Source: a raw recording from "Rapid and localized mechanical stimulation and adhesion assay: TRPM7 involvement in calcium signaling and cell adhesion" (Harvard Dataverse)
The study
The authors vibrate the gel beside single human umbilical vein endothelial cells (HUVECs) with a glass probe and record intracellular calcium. One series varies the gel coating; another compares TRPM7 siRNA with non-targeting siRNA.

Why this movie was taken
It is one of many recordings in the coating series, in the full-coating control (20 kPa polyacrylamide, crosslinker-activated, full fibronectin; no siRNA; 37 C). Left: DIC. Right: same field, YPet/ECFP ratio of the Cameleon calcium sensor, higher meaning more calcium; log colours: blue <=1.5, cyan 2.0, green 2.7, yellow 3.7, red >=5. Brightness follows sensor fluorescence; colour in dim areas is unreliable, and YPet saturation lowers the ratio in the brightest pixels. 40x widefield; about 0.4 µm per pixel (inferred). 18 unevenly spaced frames: 0-120 s every 30 s, then 242, 248, every 10 s from 258 to 328, then 358, 388, 418 s. One stimulus falls in the gap between frames 5 and 6. Per the paper, the probe was set 6 µm from the cell edge, vibrated briefly (about 207 Hz) and lifted. The vibration is not filmed and the probe position is not logged. Fluorescence was smoothed and background-subtracted, without bleach or drift correction.

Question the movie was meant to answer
Does the calcium ratio in the cell differ before and after the stimulus, and if so, where and for how long?

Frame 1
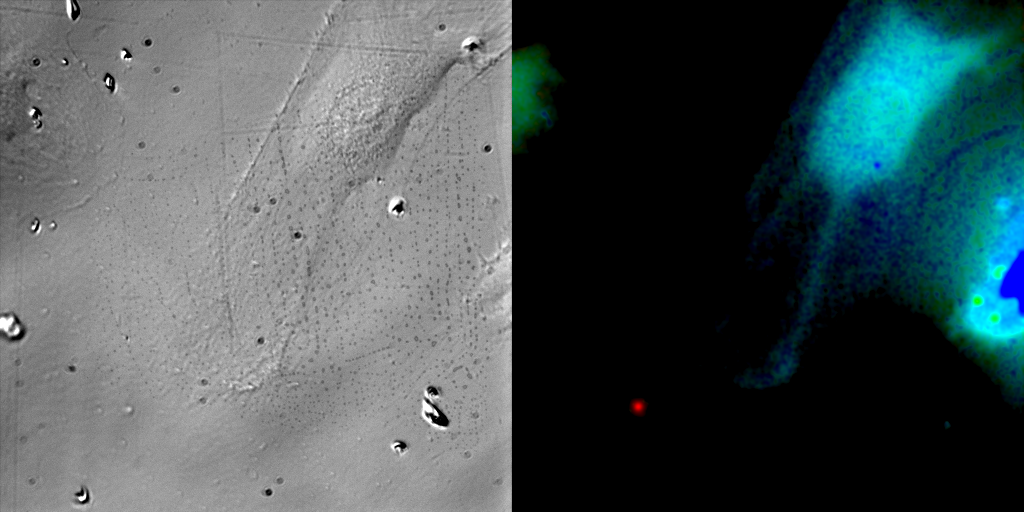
The main subject is a human umbilical vein endothelial cell, which normally lines a vessel and senses stretch and flow. It grips the fibronectin-coated gel, presumably through integrins linked to contractile actin, so shaking the gel should pull on its adhesions. In earlier work vibrating gels under HUVECs, calcium entering through stretch-activated channels triggered the response, and release from the endoplasmic reticulum spread it through the cell (PMC3203865); pumps then return cytosolic calcium to its low resting level. The TRPM7 knockdown series asks whether that channel contributes, while this recording supplies the full-adhesion control. Cameleon reports the result: calcium binding to its calmodulin folds the sensor, raising energy transfer from ECFP to YPet and hence the ratio.

No stimulus has been given yet. The cell is well spread, with a thick, granular body and a long, broad, very thin sheet reaching away from it, thickened along one margin where most of the sheet's sensor lies. Its body holds a nearly uniform ratio of about 2, with no local hotspot or wave, consistent with resting calcium, although one frame cannot exclude slow oscillation. The sheet contains too little sensor for its lower apparent ratio to be trusted. A strongly expressing neighbour has a very low-ratio core that probably reflects YPet saturation rather than low calcium.

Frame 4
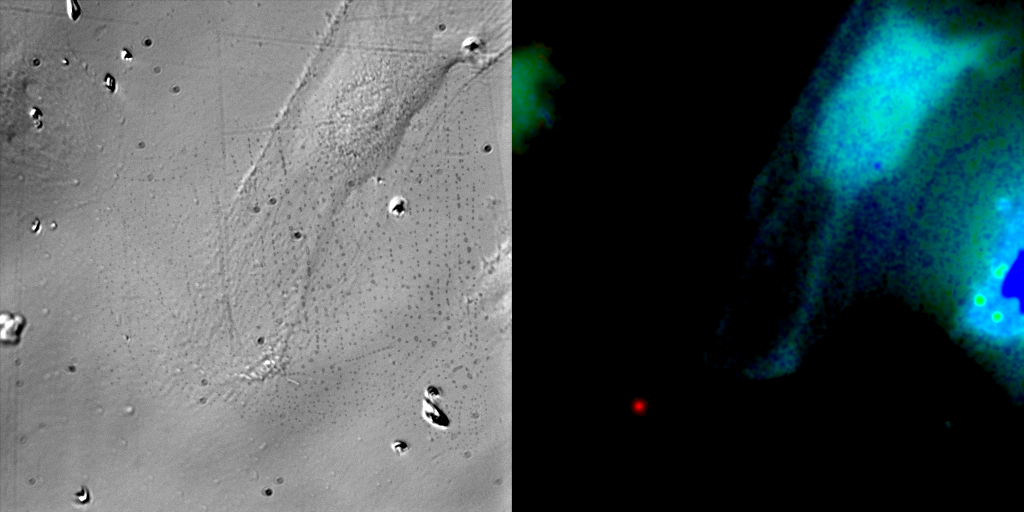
The endothelial cell holds its calcium at rest: across four unstimulated frames (the current one is about 90 s by the acquisition schedule), Cameleon in the cell body stays uniformly near 2, with no wave or local flash. Leak and entry are probably balanced by calcium pumps in the plasma membrane and endoplasmic reticulum. This strengthens the baseline, though spikes shorter than the 30 s sampling could be missed.

Steady calcium does not mean a still cell. The far margin of the thin sheet retracts about 4 µm toward the body, its granular patch gathering into a ridge, and the sensor there brightens slightly as if cytoplasm were collecting. The body and the surrounding gel stay in place and in focus, so the cell is pulling in one end, probably as actomyosin tension overcomes weakening adhesions.

The bright neighbour's lower rim drops slightly in ratio by the second frame and then levels off. A settling calcium level is possible, but near-saturated YPet there makes that uncertain.

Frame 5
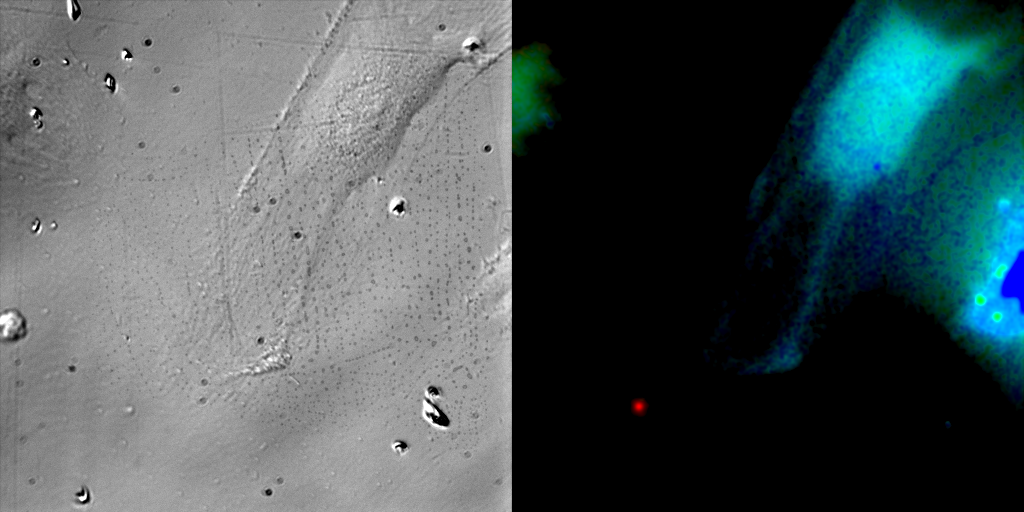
The endothelial cell keeps pulling in the far end of its thin sheet while calcium in its body stays at rest. In DIC the granular patch at the tip condenses further into an arched ridge, and the sensor-filled end draws back toward the body by roughly another 2 µm, making about 6 µm since the start. The rest of the cell and its surroundings keep the same place and sharpness, so neither drift nor focus explains it. Probably the edge has lost some grip and is folding back as actomyosin contracts, while adhesions elsewhere hold, since the body outline does not move.

Cameleon in the body stays near 2, so this remodelling goes with no cell-wide calcium rise; a small local signal at the dim tip cannot be excluded. The neighbour shows no clear further change. This fifth frame (120 s by schedule) completes the resting baseline, and retraction that predates the stimulus should not later be credited to it.

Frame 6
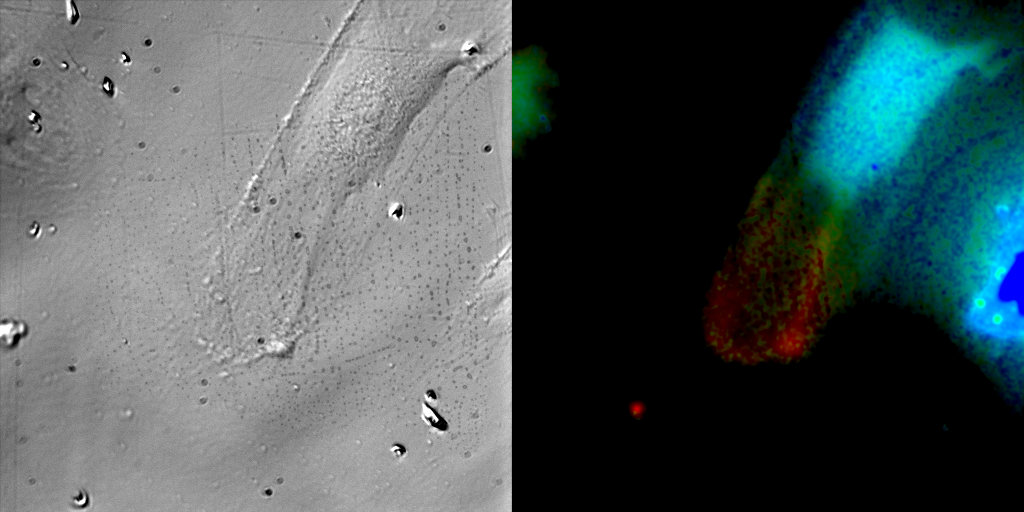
The endothelial cell now holds high calcium at its far end while its body stays at rest. This is the first frame after the stimulus (242 s by schedule). Cameleon reads near or above 5 across the distal sheet, strongest at the tip and both margins, and falls steeply to about 2 where the sheet meets the body. Sensor there is dim, so the exact value is uncertain, but an equally dim region beside the neighbour does not jump, which argues against a general artefact.

Calcium probably entered through force-opened channels near the probe, perhaps boosted by store release: in similar HUVEC work, removing external calcium abolished most such responses (PMC3203865). A local membrane leak is also possible. Buffers and pumps may be confining it, or a wave may have been caught before reaching the body.

During the gap the tip also pulled in by another 6 to 8 µm relative to the gel, its arched ridge balled up into a thick knob, and beads appeared along the rim. That is about the pace of retraction before the stimulus, so neither the vibration nor calcium can be credited with it.

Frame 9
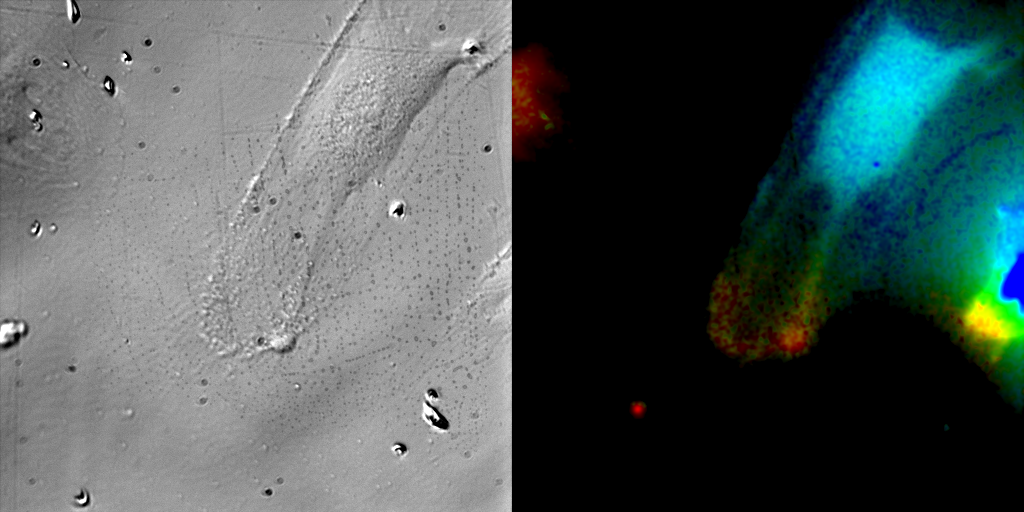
The endothelial cell's calcium signal briefly invades the body, then is cleared back toward the tip. Within 6 s of the previous frame (248 s by schedule) its front advances about 35 µm, and Cameleon at the base of the body reaches about 4, grading to near 2 farther up. By 258 s the base has fallen to about 2.6 while the sheet is still high, and by 268 s, now, the body and proximal sheet are back near rest while the tip stays above 4. So the earlier frame did catch a wave on its way in. Its speed of roughly 6 µm/s suggests some store release helped diffusion, but its fading with distance suggests too little to sustain it through the thick, pump-cleared body; most untreated HUVECs in similar work responded throughout, and cells with emptied stores mostly locally (PMC3203865). The lingering tip suggests continuing entry there.

As the body recovers, two neighbours respond: the bright one's lower rim, barely up at 258 s, rises above 3, and a dim, apparently separate cell jumps to near 5. A diffusible signal such as ATP would fit, though delayed direct or spontaneous responses remain possible.

Beads along the distal rim roughly double after 248 s, probably calcium-assisted blebbing or contraction.

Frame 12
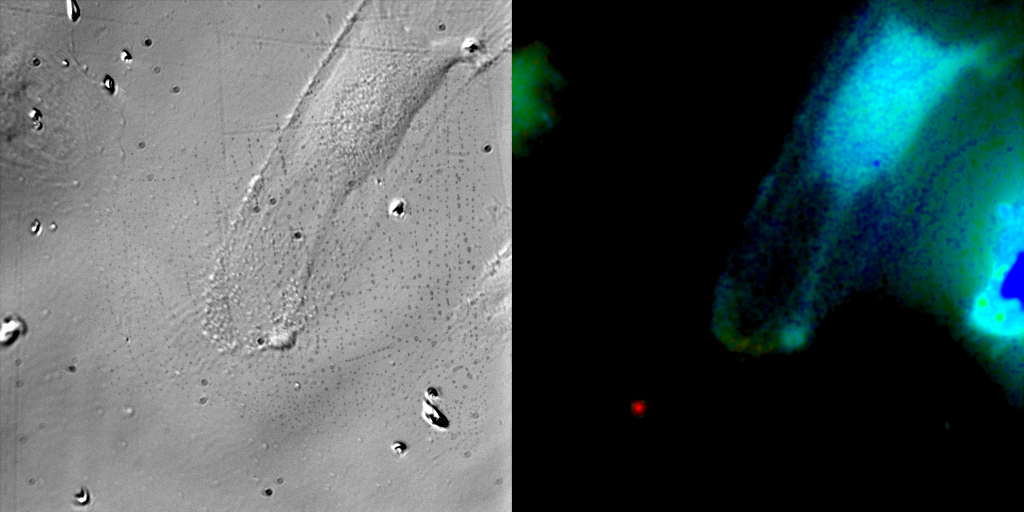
The endothelial cell is now clearing the calcium left at its far end. Cameleon in the distal knob falls from about 4.3 to 3.6, 2.6 and then 2.1 in successive 10 s frames (268 to 298 s by schedule), while the body stays near rest. Entry has probably slowed enough for pumps and exchangers to win, which argues against a large, lasting membrane leak. Only the extreme rim remains raised, perhaps from residual entry there, though its sensor is dim.

The bright neighbour runs through its own transient. Its lower rim peaks at 278 s as a weaker rise spreads inward through the cell; by 298 s the rim is near 2, except for small round foci near 2.4, possibly organelles or sensor clusters. A response starting at a free edge, rather than along the border with the target's body, fits a diffusible signal better than calcium passed directly through that border. The dim distant cell stays high through 278 s, then falls to about 2.5, its level before the stimulus.

The tip's beading persists and its edge draws in by another 1 to 1.5 µm, so the remodelling outlasts most of the calcium rise.

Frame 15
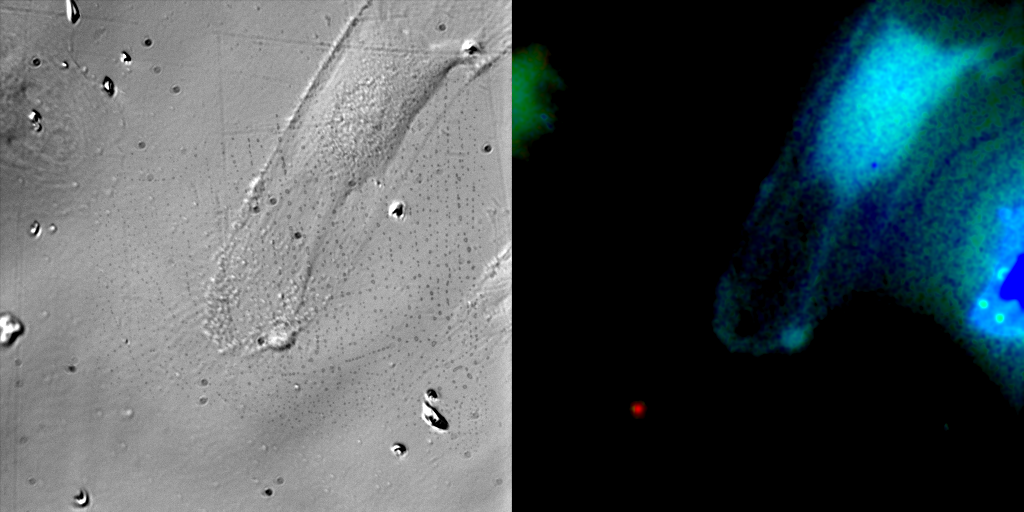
The endothelial cell has finished clearing its stimulus-linked calcium. Cameleon at the extreme distal rim, the last raised site, falls to about 2 or below by the next 10 s frame (308 s by schedule), and no rebound follows through 328 s, now. The tip signal therefore lasted roughly a minute after it was first caught, against 10 to 20 s in the body; the two-minute gap hides its onset. Such complete recovery suggests that entry has stopped and the membrane has stayed or become tight, and the absence of a second wave argues against sustained oscillation.

The bright neighbour also settles, its lower rim slipping from near 2 to about 1.8, its resting level, mostly by 308 s. Its round foci dim with it while remaining higher, so they are more likely sensor clusters or organelles than separate calcium sources. The dim distant cell holds near 2.5, also its starting level, so both neighbours have fully recovered.

The distal margin stays beaded, with little further retraction, so its remodelling no longer needs raised calcium to persist. The tip knob also keeps more than twice the sensor brightness it had before the stimulus, so cytoplasm has gathered there lastingly.

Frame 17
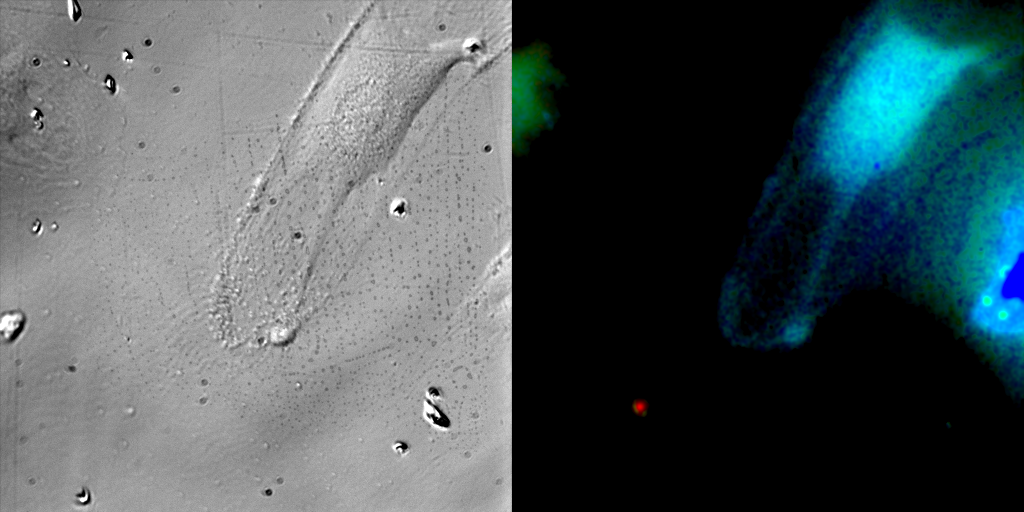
The endothelial cell stays at resting calcium while its far end keeps pulling in. Through two 30 s steps (358 and 388 s by schedule), Cameleon in the body holds near 2 and the distal rim and knob show no renewed rise, so entry has not visibly restarted; brief spikes between frames could be missed.

The beaded margin and sensor-filled rim move toward the body by roughly 1 µm more than the field drift, while the body keeps its place relative to the surroundings. Beads thin slightly along the very tip but stay dense along the side of the sheet, so any flattening or resorption of blebs is local. Residual actomyosin tension on weakened adhesions probably drives the retraction, now several-fold slower than before the stimulus. Because it also occurred then, it does not seem to need sustained high calcium, though the earlier rise may have added to it.

The bright neighbour's lower rim stays near its resting level: a slight rise at 358 s is shared by the target's body and is gone by 388 s, so it is not a second transient. The dim distant cell stays near 2.5.

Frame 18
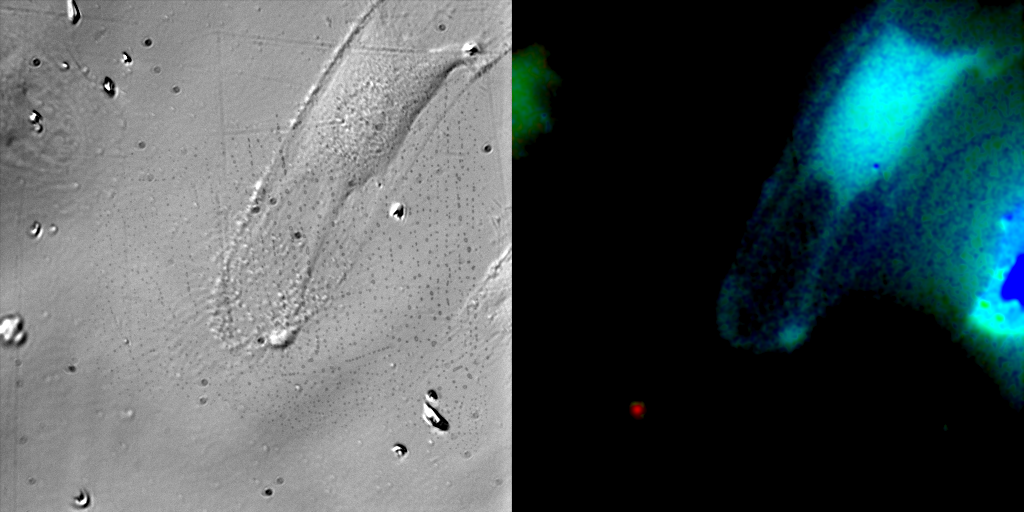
The target endothelial cell ends near resting calcium (418 s by schedule). Cameleon reads about 2 in the body, marginally above the previous frame, and the distal knob shows no renewed signal. So slight and uniform a shift, with no wavefront, is not evidence of new entry.

The bright neighbour changes more. Its lower rim rises from about 1.8 to 2, and its foci rise with it. Part of this is a small increase shared by every cell, so it is probably not calcium, but the rim rises beyond it, about as far as in the first step of its earlier transient. A modest second calcium rise, perhaps from its own stores, is possible; so is a change in focus or YPet saturation. The last frame is also displaced, though a similar displacement just after the stimulus left this rim unchanged. No later frame tests it.

The target's distal margin moves little beyond the field drift, so retraction has nearly paused, while its beading persists.

Overall, the stimulus was followed by a tip-weighted calcium rise that briefly reached the lower body and cleared within about a minute of first being seen. This single recording cannot identify the channel involved or show whether adhesion or TRPM7 is required.

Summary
An endothelial cell keeps cytosolic calcium low with pumps and exchangers; force on its adhesions or membrane can admit calcium, which store release may amplify. Times follow the acquisition schedule. From 0 to 120 s Cameleon in the body stayed near 2, while the distal edge was already retracting, by about 6 µm. At 242 s, the first frame after the stimulus, the distal sheet read near or above 5 and the body was still at rest; the tip had pulled in another 6 to 8 µm, at about its earlier pace, and balled into a knob. At 248 s a graded rise reached the lower body, to about 4 at its base; by 268 s the body was near rest. The tip cleared through 298 s and its rim by 308 s, presumably because entry slowed and pumps prevailed. Two neighbours rose around 258–268 s and later recovered. The distal margin was beaded by 242 s, more densely by 268 s, and stayed so to 418 s, while retraction slowed. No second target-cell rise was seen.

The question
Yes, the ratio differs, but the movie answers only partly. Compared with the five baseline frames (0–120 s), Cameleon rises strongly in the distal sheet at 242 s and briefly in the lower body at 248 s, with about 2.6 left at its base at 258 s. The upper body stays near 2. Recovery takes 10–20 s in the body and about a minute at the tip after first detection; the target then stays near rest through 418 s. Onset and true peak may lie in the 120–242 s gap. Sensor at the tip is dim, so the amplitude is uncertain. Two other full-coating recordings also rose first at one end, while one uncoated and one low-fibronectin recording stayed flat, so the rise is not an automatic result of the procedure. Without a sham stimulus or logged probe position, vibration is the likely cause, not a proven one.

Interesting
First, two neighbours peaked as the target's body recovered, including an apparently separate cell that rose from about 2.5 to near 5 by 268 s. The bright neighbour's rise began at its free lower rim and spread inward. This could mean paracrine ATP signalling, although gap junctions carry most such waves in touching HUVECs (PMC3531288). Confidence is moderate in the delay and low in the mechanism; apyrase, P2 receptor blockers and gap-junction blockers would test it.

Second, the front crossed about 35 µm in 6 s, then faded and left the upper body at rest. In similar work 80% of untreated HUVECs responded throughout and 20% locally, and emptying stores or blocking phospholipase C made most responses local (PMC3203865). This cell may have had too little store release to sustain a wave. Confidence is moderate in the pattern and low in the cause. Faster imaging together with an endoplasmic reticulum calcium sensor would show whether stores contributed.

Third, the distal margin became beaded across the stimulus gap and stayed so once calcium had recovered, suggesting blebbing or lasting cortical change. Confidence is moderate in the beading and low in a calcium cause: retraction began earlier, and in the low-fibronectin recording a lamella collapsed into a beaded ridge across the gap with no ratio rise in the frames. Sham controls, BAPTA, ML-7 (blebbistatin's fluorescence interferes with this sensor, PMC3203865) and live actin and membrane labels would test it.

